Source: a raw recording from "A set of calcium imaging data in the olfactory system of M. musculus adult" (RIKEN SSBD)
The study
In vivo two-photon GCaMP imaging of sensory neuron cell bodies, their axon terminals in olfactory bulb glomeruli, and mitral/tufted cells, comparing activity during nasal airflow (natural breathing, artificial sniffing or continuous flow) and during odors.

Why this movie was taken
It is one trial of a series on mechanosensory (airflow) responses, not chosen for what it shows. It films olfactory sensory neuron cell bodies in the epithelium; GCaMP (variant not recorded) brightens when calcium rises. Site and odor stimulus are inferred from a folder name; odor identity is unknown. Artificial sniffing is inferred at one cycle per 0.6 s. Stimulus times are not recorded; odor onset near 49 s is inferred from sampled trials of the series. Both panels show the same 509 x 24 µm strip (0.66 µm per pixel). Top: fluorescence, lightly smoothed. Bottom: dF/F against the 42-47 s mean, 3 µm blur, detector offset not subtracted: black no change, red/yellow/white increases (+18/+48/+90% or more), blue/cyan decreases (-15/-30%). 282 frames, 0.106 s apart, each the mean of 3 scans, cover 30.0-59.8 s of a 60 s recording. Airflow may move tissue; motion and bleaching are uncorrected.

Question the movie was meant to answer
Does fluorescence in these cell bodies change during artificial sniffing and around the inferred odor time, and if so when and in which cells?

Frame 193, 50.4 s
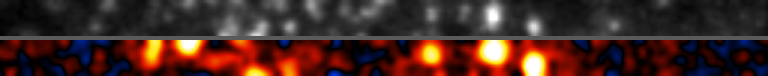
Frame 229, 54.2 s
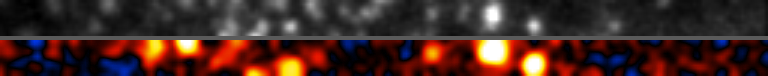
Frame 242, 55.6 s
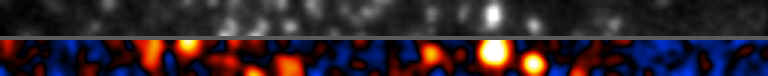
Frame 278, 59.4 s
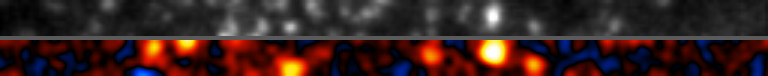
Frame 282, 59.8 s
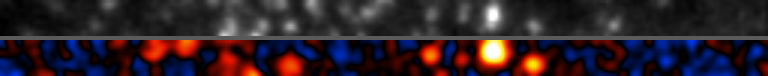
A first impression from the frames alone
Calcium rises in one neuron while it falls in others under the same stimulus. Averaged over sniffs, the site right of centre peaks near 51.4 s and falls, while the climber rises until about 54 s, holds near +45% to 57 s and is also slowest in companion trials. Neither bleaching nor a common loss of odor gives opposite trends. Inference: unequal receptor sensitivity, local odor access, cAMP-channel adaptation, or escape from depolarization block as odor or adaptation changes; the last would let a cell fire more as its transduction current wanes.

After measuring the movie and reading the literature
One smell neuron rises while neighbours fall
In four of four trials, one of nine responding mouse smell-neuron sites kept brightening for about three seconds after the other eight began to dim, but a lag of a few seconds in that one cell would be enough to explain it.

What cannot be settled comes first. The movie does not film a known odor offset or a brief pulse, so this cell's own calcium decay is unmeasured, and there is no spike recording. The time course is seen; its cause is inferred.

The observation holds for one cell. After the inferred onset near 49 s, nine measured sites brighten together. One of nine, at x=290, climbs until about 54 s and holds to about 57 s. Between 50.8-52.0 and 53.8-55.0 s it gains 0.11 to 0.21 dF/F in four of four trials; null SD is 0.025. The other eight decline in every trial, beyond 2 SD in 29 of 32 site-trials. The site 93 µm to the right loses 0.39 to 0.54. A weak site at x=316 stays flat, and two small patches in non-responding tissue also drift up.

Processing is unlikely to have made it. Three-scan averaging spans 0.1 s, against a difference of about 3 s. Motion and bleaching are uncorrected, but neighbours stay near baseline and central shifts are mostly 0.1 pixel or less. Display clipping affects S493's core, not the two cells compared. The narrow strip cuts an overlapping fast source at its lower edge; that source falls, so it hides part of the slowness and does not create it. A slow source at another depth is not excluded.

The interpretation is weaker. The reader argued that a common loss of odor cannot give opposite trends. It can, if one cell lags. Passing the right-hand site through a 4.2 s lag reproduces the climber (trial-mean R2 0.985; 0.22 without lag). In held-out trials it gives 0.966-0.981 against a ceiling of 0.974-0.984. Two results limit this. T534 as the source falls below the ceiling in trials 39 and 40. A steady step with a 2 s lag fits as well (0.986), so the input may wane or hold; it need not grow. If removal takes 1 s or less, it would have to grow. Decay constants of 8.5 to 20 s in wild-type olfactory neuron knobs make slow removal plausible (PMC2621343), not shown.

Depolarization-block escape is unneeded: a modest, smooth rise without rebound. Such silencing is reported in neurons lacking OMP (PMC7198493).

Zak et al. already report that somata in one field have highly diverse kinetics, stable across trials (PMC7335155). What remains is one clear example and a lag fit. The likely source paper, Iwata et al. 2017, could not be read.

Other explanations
1. Drive to this cell truly grows until about 54 s (growing odor access, weak adaptation, different receptor affinity): about 27%. For: inferred drive peaks at 54-56 s if tau is 1 s or less. Against: not required by any fit. Overlaps with the best explanation, since slow access is also a lag.
2. Escape from depolarization block: about 2%. Needs spike recording, not available. For: silencing by sustained depolarization occurs in OMP-knockout olfactory neurons (PMC7198493). Against: the climber has one of the smaller fractional responses and rises smoothly with no peak-dip-rebound; OMP-heterozygous neurons there keep firing.
3. Depth drift or motion: about 2%. Against: repeats in 4 of 4 trials, neighbours stay near baseline, central shifts mostly 0.1 px or less. Not closed: shift estimates do not measure depth.
4. Second overlapping source: one is present but fast and falling, so it cannot make the late rise. A slow source directly above or below the cell is not excluded: about 3%.
5. Display clipping: affects S493's core only (about half its pixels) and slightly T534 (2-7%); none in the climber or the site right of centre. Rejected as the cause.
6. Indicator saturation or shared indicator kinetics: a monotone instantaneous curve cannot move a peak (inference). Indicator kinetics would have to differ between cells.
7. Bleaching: opposite sign to the climb. Resting brightness did fall across trials (0.261 to 0.214).

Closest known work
Nearest: PMC7335155 (Zak et al. 2020, opened). Same: GCaMP imaging of olfactory neuron somata in living mice; says calcium response kinetics across neurons in one field are 'highly diverse' and each cell's waveform is 'remarkably stable across trials of the same odor when respiration is stabilized' (its Supplementary Fig. 1, not seen). Left as new: only the explicit case of one cell rising as others fall, and the lag fit.
PMC2621343 (opened): calcium removal from olfactory neuron knobs takes many seconds, slower without OMP or with Na/Ca exchange blocked. Differs: isolated epithelium, knobs.
PMC7198493 (opened): depolarization silencing in OMP-knockout neurons under repeated stimuli. Differs: firing, and no late climb under constant odor in the passages read.
PMC6597857 (opened): olfactory axon inputs vary in latency, rise time and duration after one inhalation. Differs: glomeruli, single sniffs.
PMC8085013 (opened): a weak agonist evoked a more slowly developing calcium influx. Differs: HEK293 cells, 10-minute application.
PMC9354957 (opened): methods for imaging these somata; the passages read give nothing on kinetics.
PMC4585128 (not opened): prolonged odor lowers glomerular responses through reduced peripheral input.

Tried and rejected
Sniff-locked modulation as a test of following: 1.67 Hz modulation is present before odor and in non-responding cells, so motion or airflow is mixed in. The climber's modulation grows only as its brightness does (1.39 against 1.43), whereas the site right of centre's grows more (3.5 against 1.8); compatible with lag, but C253 and D225 behave like the climber, so not counted.
S493's core trace as a lag source (R2 0.990, tau 1.9 s): withdrawn, because about half its pixels are clipped; replaced by its unclipped flank.
Unsmoothed single-trial lag fits (R2 0.74-0.87 against ceilings of 0.81-0.90) fell below the ceiling; replaced by held-out fits on sniff-smoothed traces.
Waning drive as the only lagged input: rejected, a steady step fits as well.
Two-component NMF: a fast edge source and a slow cell in all four trials.

